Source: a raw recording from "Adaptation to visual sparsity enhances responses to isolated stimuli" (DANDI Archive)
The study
The authors image genetically targeted neurons of the motion-vision pathways in the optic lobe of living, head-fixed Drosophila by two-photon microscopy while the fly views light and dark patterns. They ask whether and how these neurons adapt to stimulus sparsity, that is, whether contrast changes are rare and isolated or dense.

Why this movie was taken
It is one of many recordings across cell types and flies, not chosen for what it shows. Tm1 neurons (OFF-pathway medulla cells; R41G07AD, R74G01DBD split driver) express GCaMP6f (brighter = more calcium) in a female aged 2-7 days. One optical plane. Top: fluorescence, background-subtracted, fixed contrast. Bottom: difference from each pixel's median in this clip (grey none, white brighter, black dimmer). This is the first minute (0-59.69 s) of a 13 min recording: 195 frames, each averaging 4 raw frames, about 0.31 s apart at the stated 13 frames/s (the file also carries a conflicting rate of 3). Stimuli and their times are not recorded; scale and orientation are unknown. Smoothing and averaging hide fast or fine detail. Speckle is photon noise; paired black and white edges may be tissue motion, faint stripes stray stimulus light. Alignment jumps were undone in 10 raw frames; residual whole-image jumps are not neural activity. Bleaching was not corrected.

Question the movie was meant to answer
Does Tm1 calcium change during visual stimulation, and if so where, when and in which direction?

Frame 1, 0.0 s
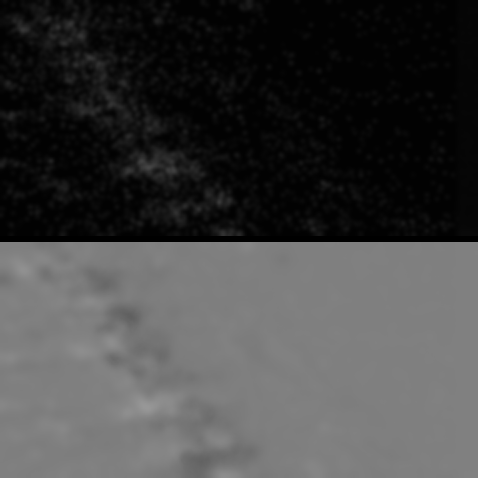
Tm1 neurons are columnar cells of the fly's optic lobe. From other work, they occur about once per visual column, receive input in the medulla largely from the lamina cell L2, and send a cholinergic axon to the first layer of the lobula, where it contacts the direction-selective T5 dendrites [PMC6338461]. Darkening normally depolarizes Tm1 and lets calcium in, whereas bright bars evoked no calcium response in Tm1 terminals [PMC8371135], so neighbouring columns together carry a map of local light decrements. The experiment probes how strongly these cells signal a contrast change, and whether that depends on how rare such changes are. GCaMP6f reports the calcium, with its own rise and decay slowing the readout.

At the start, Tm1 processes form a dim, patchy oblique band, probably a row of columnar arbors or terminals cut by the optical plane; which layer it belongs to cannot be told here. Their calcium appears low to moderate, with no patch standing out as strongly active. Against the clip median, the band is dimmer along one flank and slightly brighter in patches on the other. That pairing fits tissue sitting slightly displaced better than some columns being inhibited and others excited, so I would not yet call it a response. The region beyond the band holds little labelled neurite.

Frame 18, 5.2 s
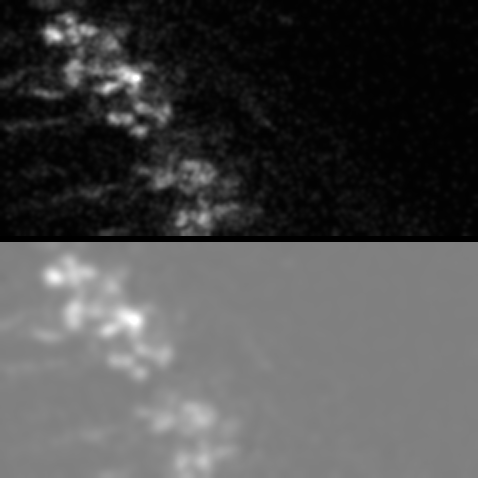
Tm1 neurons now show repeated, column-specific calcium rises. The lower cluster climbs first and leads until 3.1 s; the middle columns join briefly at 1.8 s and again, with the upper-middle ones, by 3.4 s, while the uppermost arbors stay near their median. By 4.3 s the whole row is at or below its median. The next rise has an order: the lowest arbors brighten at 4.6 s, they still lead most of the row at 4.9 s, and by 5.2 s the upper columns are strongest.

Because the leading column changes, a single shared gain change cannot explain this. Local darkening reaching different columns at different times, depolarizing Tm1 through its L2-dominated input, probably does. One clue supports it: photon noise in the empty part of the field, which stray stimulus light raises, is high from 4.0 to 4.6 s and falls back by 5.2 s, just as Tm1 calcium climbs. The screen therefore probably brightened and then darkened, although this is indirect. Thin neurites joining the arbors, probably axons, also brighten at 5.2 s, consistent with calcium rising beyond the arbors. The arbors now lie on the flank that looked dim at the start, supporting the earlier displacement reading.

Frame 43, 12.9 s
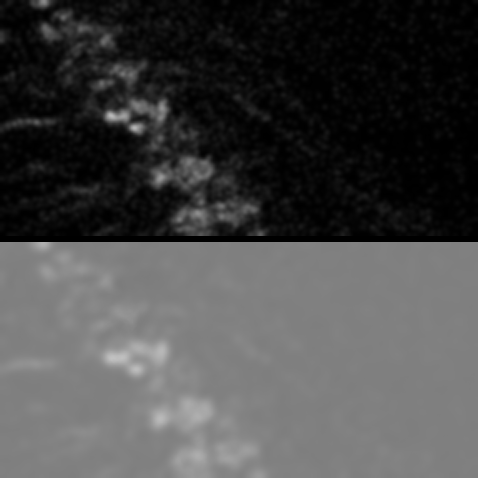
Tm1 calcium has settled into a rhythm of about 2 s, and each cycle passes up the row. The lowest arbors peak near 7.1, 8.9, 11.1 and 12.9 s, and the uppermost near 5.5, 7.4, 9.5 and 11.4 s, roughly 0.5 s behind the lowest within a cycle; the whole row returns to about its median between cycles, at 6.5, 8.3 and 10.2 s. The upper-only activity at 7.7 and 11.7 s is therefore the tail of a cycle, and the raised middle and lower arbors at 12.9 s are the start of the next one.

A dark bar, edge or grating repeatedly moving across the retinotopic array, driving each column through L2 in turn, probably explains this. The photon noise of the empty field, a rough gauge of stray stimulus light, swings with the same period and is low when Tm1 calcium is high, as expected of OFF cells. The arbors keep their shape and place, so refocusing explains this poorly. Calcium clears within about a second of each peak.

The axon-like neurite level with the middle cluster is bright at 11.7 and 12.9 s, although its link to that cluster is unproven. Responses do not simply run down: the uppermost arbors grow up to 11.4 s, while the upper-middle group shrinks to about half. Adaptation, a changing stimulus or a slight change of focus could each cause that mixture.

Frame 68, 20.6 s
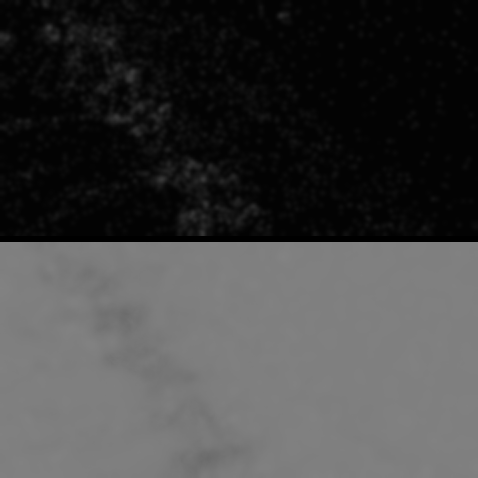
The 2 s Tm1 rhythm runs for two more upward cycles after a row-wide peak, weakens, and stops, leaving a row-wide low in calcium. The middle and uppermost arbors peak strongly around 13.5 s and the uppermost are already falling at 14.2 s. The lowest arbors lead again at 14.8–15.1 s and the uppermost follow at 15.4–15.7 s, with an axon-like neurite beside the lower arbors bright. In the last cycle the lowest arbors lead at 16.6–16.9 s and the uppermost follow at 17.2–17.5 s, about half as strongly.

From about 17.5 to 19 s the arbors look smeared and displaced, so the end of that cycle is partly hidden. By 19.4 s nearly the whole row is below its median, and the familiar outlines are back in place by 20.6 s, which favours a real calcium drop over lost focus. The empty field's photon noise stays low from 17.2 to 20.6 s, so the screen was probably dark and steady. Tm1 thus seems to signal the darkening rather than lasting darkness, with drive from L2 waning once the scene stops changing. Because the median includes active periods, this low need not lie below resting calcium, and it does not by itself show adaptation.

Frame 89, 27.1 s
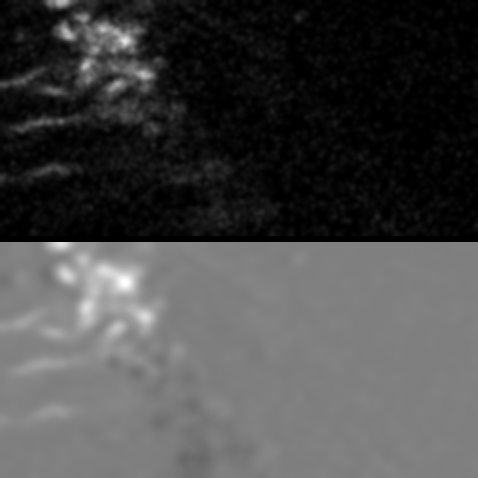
Tm1 calcium rises briefly in the lowest columns, returns to its low, then surges from the top of the row. The lowest arbors rise at 21.5 s and peak clearly at 21.8–22.2 s, with only a small rise in the middle columns; a patch at the very top is raised at 22.2–22.5 s, and most of this has gone by 23.1 s. Photon noise in the empty field steps up at 20.9 s and stays up, so the screen probably turned brighter just before, and small dark features on it may drive these few columns.

From 24.0 to 25.8 s the whole row sits below its median. The very top then brightens at 26.5 s and is very strong at 26.8 s; by 27.1 s the upper arbors have joined while the lower half stays low. Darkening that starts in the upper columns' part of the visual field probably depolarizes them through L2. The row has moved slightly, but a small shift cannot produce so large and one-sided a rise. Several axon-like neurites brighten too, the uppermost already at 26.8 s, so calcium probably rises along the processes that carry the signal onward. The lowest of these lies beside quiet arbors, which weakens the earlier idea that neurites belong to the cluster level with them; its active arbor may be out of plane.

This large response after a lull could reflect recovered sensitivity or simply a stronger stimulus.

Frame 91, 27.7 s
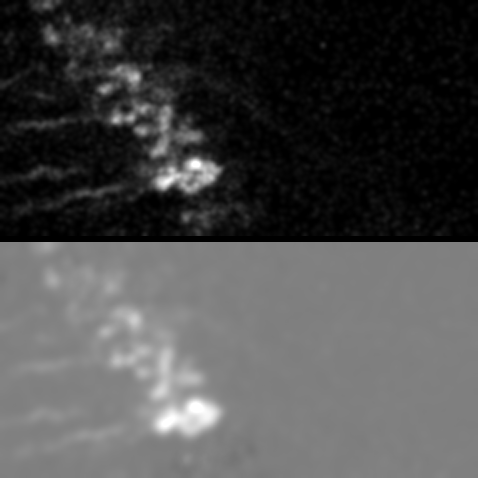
Tm1 calcium rises sequentially down the row of columns, reaching different arbors at different times within about 0.6 s. The upper arbors dominate at 27.1 s. By 27.4 s the middle columns peak while the uppermost fall, and at 27.7 s a lower cluster that had been quiet becomes by far the strongest. The columns just above it remain raised, and the lowest arbors stay near or below their median.

A dark edge or bar sweeping across the retinotopic array, depolarizing each column through L2 in turn, probably explains this, though separate dark flashes could give the same order. A small tissue shift could not light successive arbors. From other work, T5 derives direction by comparing such timed inputs; Tm1 itself need not be direction-selective.

The neurite running to the lower cluster brightens faintly at 27.4 s, before that cluster peaks, and the neurite leading to the middle columns was bright before they were. This revives the idea that neurites belong to the adjacent arbors, so those lit beside quiet columns at 27.1 s may have been early rather than unrelated.

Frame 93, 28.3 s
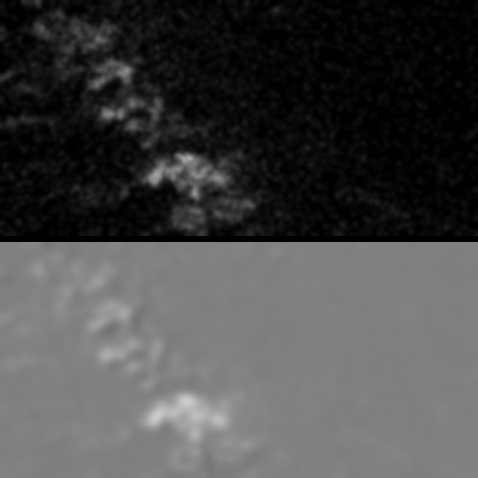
The wave of Tm1 calcium reaches the bottom of the row only weakly, and the lower cluster then begins to recover. At 28.0 s that cluster is still strong while the lowest arbors, near or below their median at 27.7 s, rise modestly. By 28.3 s the cluster has dropped well below its peak but still leads, and the lowest arbors are only slightly raised. This order extends the downward sequence, as expected if a dark edge crosses successive columns and L2 drive then wanes, with calcium clearance and GCaMP6f decay setting the slower fall.

The tissue also moves: arbors blur at 28.0 s and reappear displaced at 28.3 s, so a focus change may contribute to both the weak rise and the drop. The middle columns' sharper look at 28.3 s is therefore not a second response. The neurite beside the lower cluster fades before the cluster does; thin processes may clear calcium faster, but it could simply have left the plane.

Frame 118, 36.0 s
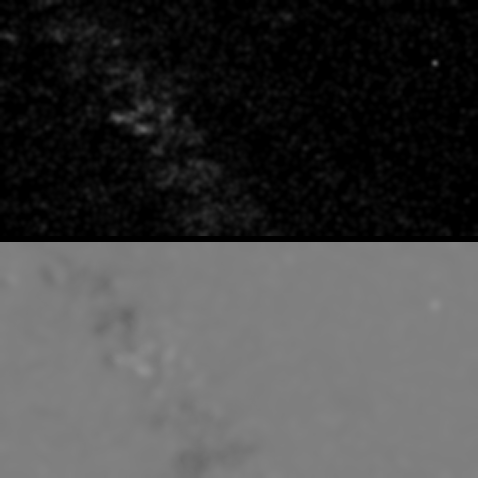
Tm1 calcium clears from the row after the wave, then returns in different columns, most strongly at the very bottom. By 29.5 s the lower cluster has fallen to about its median. At 30.8 s one upper-middle group rises modestly while the lowest arbors sit slightly below theirs. At 32.0 s those lowest arbors surge to a very strong peak, with the upper-middle group still raised and the columns between them quiet.

Two separated active groups fit distinct dark features driving L2 at different places better than a single sweeping edge. The surge also shows that the weak response at 28.3 s did not reflect insensitive cells; weaker input or poor focus probably limited it.

The lowest arbors are still clearly raised at 33.5 s and near baseline by 34.8 s, a slower fall than the earlier one-second drops, perhaps from prolonged input or GCaMP6f decay. At 36.0 s some middle arbors brighten modestly; displacement exaggerates the dark flanks around them.

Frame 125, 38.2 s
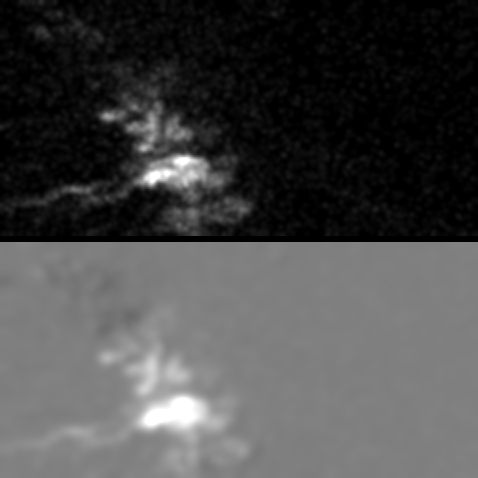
Tm1 calcium now rises in sequence up the row, the reverse of the wave at 27 s. The middle arbors' modest rise lasts through 36.3 s and fades by 36.9 s. The lowest arbors then brighten at 37.5 s, and by 37.8 s the lower cluster above them has surged to a very strong peak. At 38.2 s the middle columns join in as the lowest ones decline, while the uppermost stay slightly below their median.

A dark edge crossing the retinotopic array in the opposite direction, driving each column through L2, probably explains this, though flashes in that order remain possible. The lower cluster responds strongly in both sequences, as expected if Tm1 signals local darkening and leaves direction to T5.

The neurite now appears continuous with the lower cluster, strengthening their link. It is faint at 37.8 s and bright at 38.2 s, after the cluster surges, so the earlier neurite-first order at 27.4 s is not a fixed rule; slight focus changes may alter its apparent timing.

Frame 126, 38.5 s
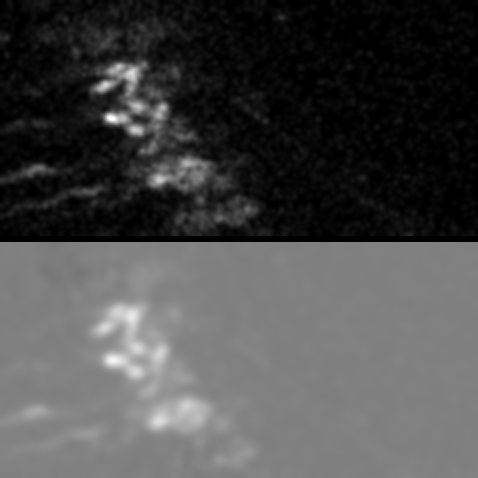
The rise in Tm1 calcium travels on up the row, leaving the lower cluster as it recruits the columns above. Upper-middle arbors that sat slightly below their median at 38.2 s are now strongly raised, the middle arbors beneath them have brightened further, and the lower cluster has dropped well below its peak while staying above its median. The lowest arbors are only faintly raised, and the very top of the row has barely responded.

This extends the upward sequence and strengthens the idea of a dark edge crossing neighbouring columns, each depolarized by L2 as its patch of visual field darkens. The lower cluster's fall within about 0.3 s probably reflects waning drive and calcium clearance, but its altered texture and slight displacement suggest focus contributes.

A second neurite, pointing toward the middle columns, brightens with them, while the lower one fades and loses its visible link to its cluster. This supports neurites serving nearby arbors, without proving it.

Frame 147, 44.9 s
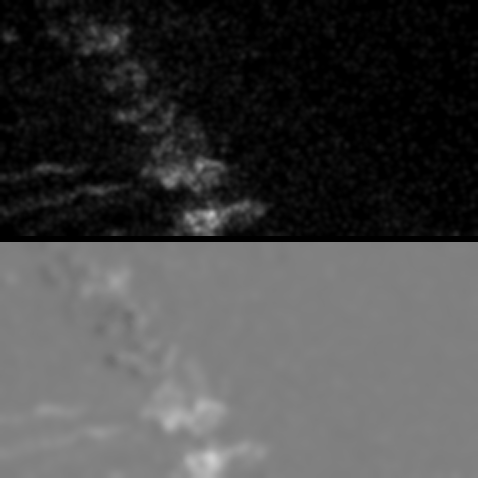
Tm1 calcium completes its upward passage to the top of the row, returns briefly in the upper-middle columns, and then rises from the bottom. At 38.8 s the uppermost arbors, near their median at 38.5 s, are strongly raised while the lower cluster has dropped, so the wave crosses the whole visible row, in about 1.1 s. By 39.1 s most columns have fallen well back. The middle and upper-middle arbors then rise a second time, the upper-middle peaking at 39.7 s and clearing by 40.3 s, and the lowest arbors rise briefly at 39.7–40.0 s. A dark edge or bar explains the wave; these second rises need further darkening in a few columns, perhaps small dark features.

The row is near its median at 41.8 s, and the upper-middle arbors rise moderately at 42.2–42.5 s. The lowest arbors become strongly active from 43.1 s, peak at 44.0 s, and are still raised at 44.9 s as the lower cluster joins them. Darkening moving slowly upward, or separate dark patches driving L2, would both fit. Displacement accounts for much of the paired contrast in the upper arbors.

Both neurites are dim at 43.7 s and bright at 44.9 s, following the lower cluster more than the lowest arbors. The upper neurite lights without clear middle-column activity, weakening its earlier assignment to those columns.

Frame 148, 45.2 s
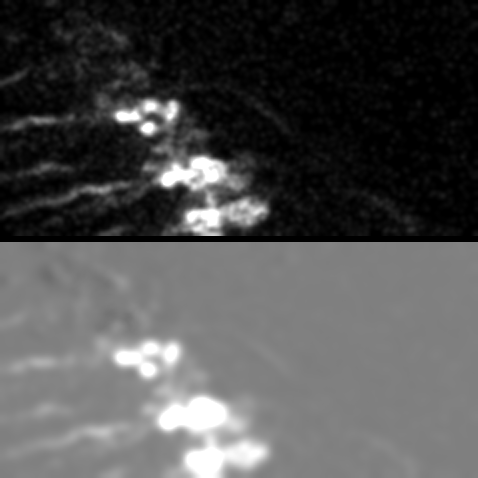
Tm1 calcium surges within about 0.3 s in three groups of columns at once: the middle arbors go from near their median to a very strong peak, the lower cluster jumps from modestly to very strongly active, and the lowest arbors climb further. The columns between the middle group and the lower cluster rise much less, and the upper arbors stay near or slightly below their median.

Two causes fit: several dark patches appearing together, each driving L2 and then Tm1 in its own columns, or a dark edge moving up the row faster than one averaged frame can resolve. The lagging columns between the groups favour patches, but their arbors may belong to a slightly different place in the visual field. A slow upward edge, considered at 44.9 s, is too slow for this step. The lower arbors stay in place, so refocusing alone cannot explain it, though it may sharpen the picture.

A neurite level with the middle arbors brightens with them, and the lowest neurite brightens and joins the lower cluster. The neurite between these two, already bright at 44.9 s, brightens less. This supports neurites serving nearby arbors, without settling which column the neurite in between serves.

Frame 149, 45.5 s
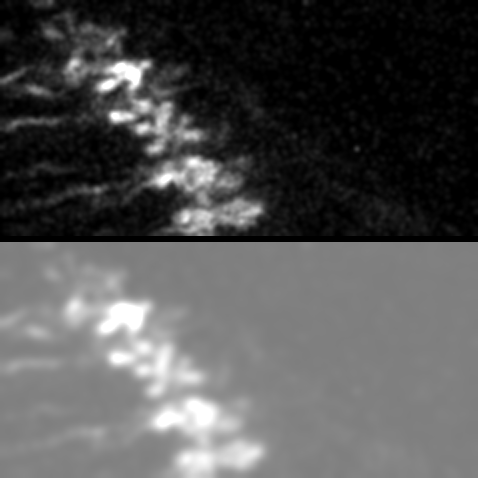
Tm1 calcium now spreads across nearly the whole row, as the columns skipped at 45.2 s join in and the first responders begin to recover. Upper arbors that were near or slightly below their median reach a very strong peak, the uppermost rise modestly, and the columns between the middle group and lower cluster become clearly raised. The middle group, lower cluster and part of the lowest arbors fall from their peaks but stay well above their median.

Darkening probably reached these columns in two steps about 0.3 s apart, with L2 drive to the first set already waning. A new dark pattern or a spreading dark region would fit; separate patches alone now seem less sufficient. The row shifts slightly, so focus may contribute to the falls, but hardly to such a strong upper rise.

Neurites beside the upper arbors brighten with them, whereas the one level with the newly recruited columns dims, so it probably does not serve them.

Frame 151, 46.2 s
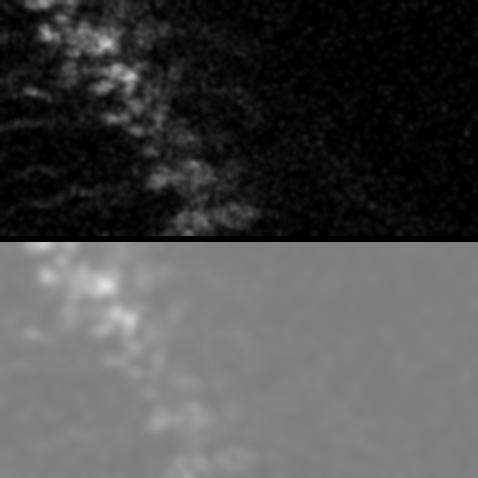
Tm1 calcium reaches the top of the row and then drains from all of it, in roughly the order the columns were recruited. At 45.8 s the uppermost arbors, only modestly raised at 45.5 s, surge to a very strong peak; the upper group stays strong, while the middle, lower and lowest arbors fall sharply. By 46.2 s the top and upper columns have dropped too but still lead, and the rest are only slightly above their median.

This third step corrects my two-step reading at 45.5 s and favours dark contrast advancing up the retinotopic array, driving L2 and then Tm1 column by column. It crosses the row in about 0.7 s, faster than the upward wave at 37.5–38.8 s, and drives the uppermost arbors harder than that wave did. A moving edge and an expanding dark region remain hard to separate, because Tm1 calcium may decay even if darkness persists. The empty field's photon noise hardly changes, though, so most of the screen probably did not stay dark.

Most neurites fade as the row does, but one beside the upper arbors outlasts the others. A slight displacement may exaggerate the final drop.

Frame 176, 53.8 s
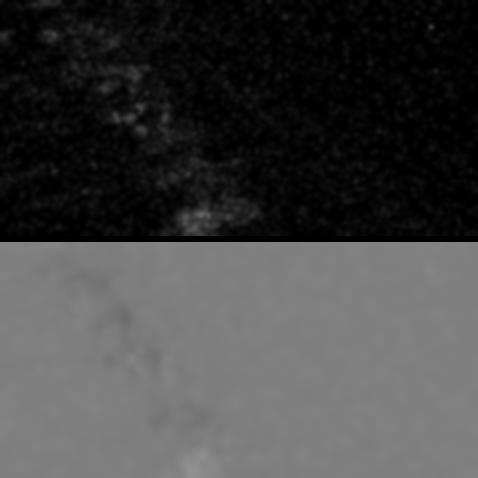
Tm1 activity clears after the upward wave, then returns in separate groups of columns rather than as another sweep. By 47.4 s the whole row is near its median and the lowest arbors are below theirs. The middle arbors rise slightly at 48.3–48.6 s. The upper-middle and then the uppermost arbors rise clearly at 48.9–49.5 s, with smaller rises at the bottom; paired edges show that displacement contributes. The lowest arbors then reach a strong peak at 51.4 s with the middle group little changed. By 52.6 s this has reversed, the middle group being modestly raised, but the lowest arbors surge again briefly at 53.2 s before falling to a faint rise at 53.8 s.

Small dark features driving L2 in a few columns probably explain this. The lower cluster between the groups stays quiet during the peaks at 51.4, 52.6 and 53.2 s, arguing against an edge crossing the row. Columns just above the middle group dip below their median at 52.6 s, but only to the level they held in the lull at 19.4–25.8 s, so loss of drive is enough and no inhibition is needed.

The neurites stay dim during both peaks of the lowest arbors, as at 43.7 s, so those arbors' axons probably lie out of plane.

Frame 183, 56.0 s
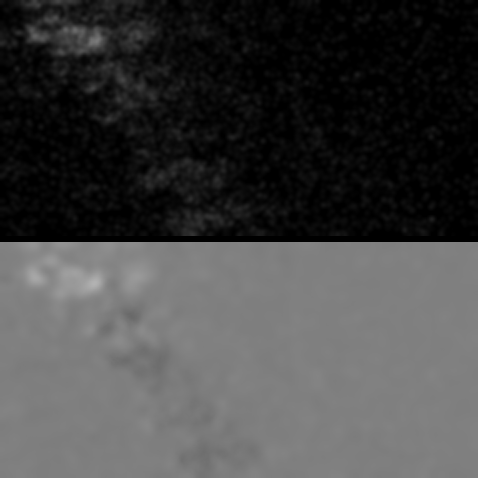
Tm1 calcium drains from most of the row, then returns in brief, separate episodes: modestly in the lower cluster and then abruptly at the top. The lowest arbors stay faintly raised until 54.5 s and settle by 54.8 s, when much of the row is slightly below its median. The lower cluster rises at 55.4 s and is already fading at 55.7 s. By 56.0 s, about 0.3 s later, the uppermost arbors become clearly active while the middle and lowest ones sit below their medians.

Because the middle columns were not recruited in between, separate dark features driving L2 fit better than one edge crossing the row. The tissue looks blurred and displaced at 56.0 s, so the fainter active patch beside the top group is uncertain, but displacement alone poorly explains so strong a local rise.

The dip seen above the middle group at 52.6 s has persisted and broadened to most of the row since that group quieted. It matches the level of the lull at 19.4–25.8 s, so these columns are probably just undriven.

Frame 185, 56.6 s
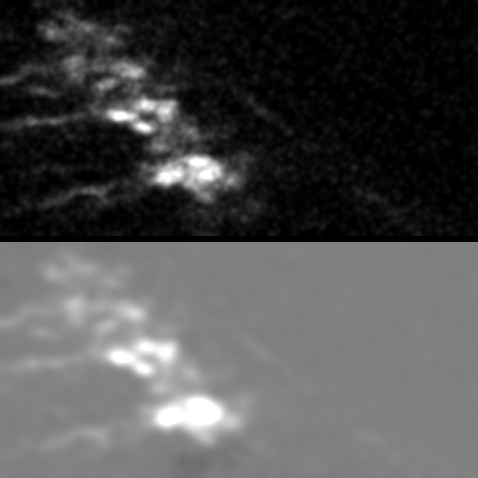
Tm1 calcium sweeps down most of the row within about 0.6 s. The uppermost arbors climb further by 56.3 s as the upper group reaches a very strong peak and the middle columns and lower cluster begin to rise. By 56.6 s the top and upper groups have fallen, while the middle group and lower cluster are very strongly active. The lowest arbors remain slightly below their median.

This corrects my 56.0 s preference for separate features: that rise at the top was probably the start of a dark edge moving down the array, driving L2 and then Tm1 column by column. The columns between the two strongest groups rise only modestly, as at 45.2 s, so they may respond later or lie partly out of plane. Tissue sharpens and shifts, but refocusing cannot explain peaks moving between groups.

Neurites level with the middle and lower groups brighten with them, supporting local pairing. Faint processes also appear beyond the row's opposite flank, possibly other parts of active Tm1 cells.

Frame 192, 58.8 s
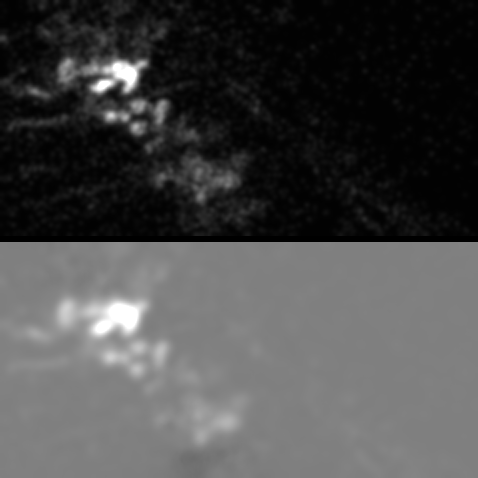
Tm1 calcium clears behind the downward sweep, then builds again mainly in the upper columns. The middle group and lower cluster fall well below their peaks by 57.2 s, and the lowest arbors show no clear rise, so the sweep probably weakened or ended above them. The uppermost arbors rise a second time, peaking at 57.5 s and returning close to their median by 58.8 s. The upper group is strongly active by 57.8 s and reaches a very strong peak at 58.8 s, with the middle group moderately and the lower cluster modestly raised throughout.

This activity lasts much longer than the sweep and does not march down the row. The empty field's photon noise drops between 56.6 and 57.2 s and stays low, so the screen probably went darker at about that time. Darkening over the upper columns' field, maintaining L2 drive, probably explains the lasting response. Shifting tissue may sharpen the arbors at 57.8 s, but their outlines are stable during the final climb, which favours real calcium entry.

The lower neurite fades with its cluster, and one near the upper group is bright from 58.2 s, again favouring local pairing. The upper group's second strong response within about 2.5 s argues against lasting desensitization there, but does not test adaptation.

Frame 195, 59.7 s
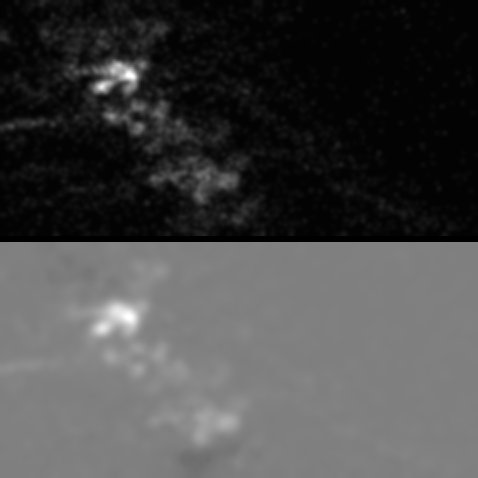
Tm1 calcium drains from the upper columns in place, with no new wave. The upper group stays very strong until 59.4 s and has clearly dropped by 59.7 s, though it still leads the row. The uppermost arbors are already near their median and stay there. The middle group weakens mainly after 59.1 s, while the lower cluster stays modestly raised and the lowest arbors remain at or below their median.

L2 drive to the upper columns probably wanes at slightly different times, and calcium clearance and GCaMP6f decay then set the fall. The empty field's photon noise stays low, so the screen is probably still dark as the response fades. The arbors largely keep their outlines, so lost focus is a weaker explanation.

The neurite near the upper group dims by 59.4 s, before that group does, whereas the one level with the middle columns stays bright as they fade; local pairing therefore remains unproven.

Over this minute, Tm1 calcium rises strongly, locally and repeatedly, first as a 2 s rhythm and later in sweeps along the row. Stray light hints at OFF responses in the rhythm, but without recorded stimulus times adaptation cannot be tested.

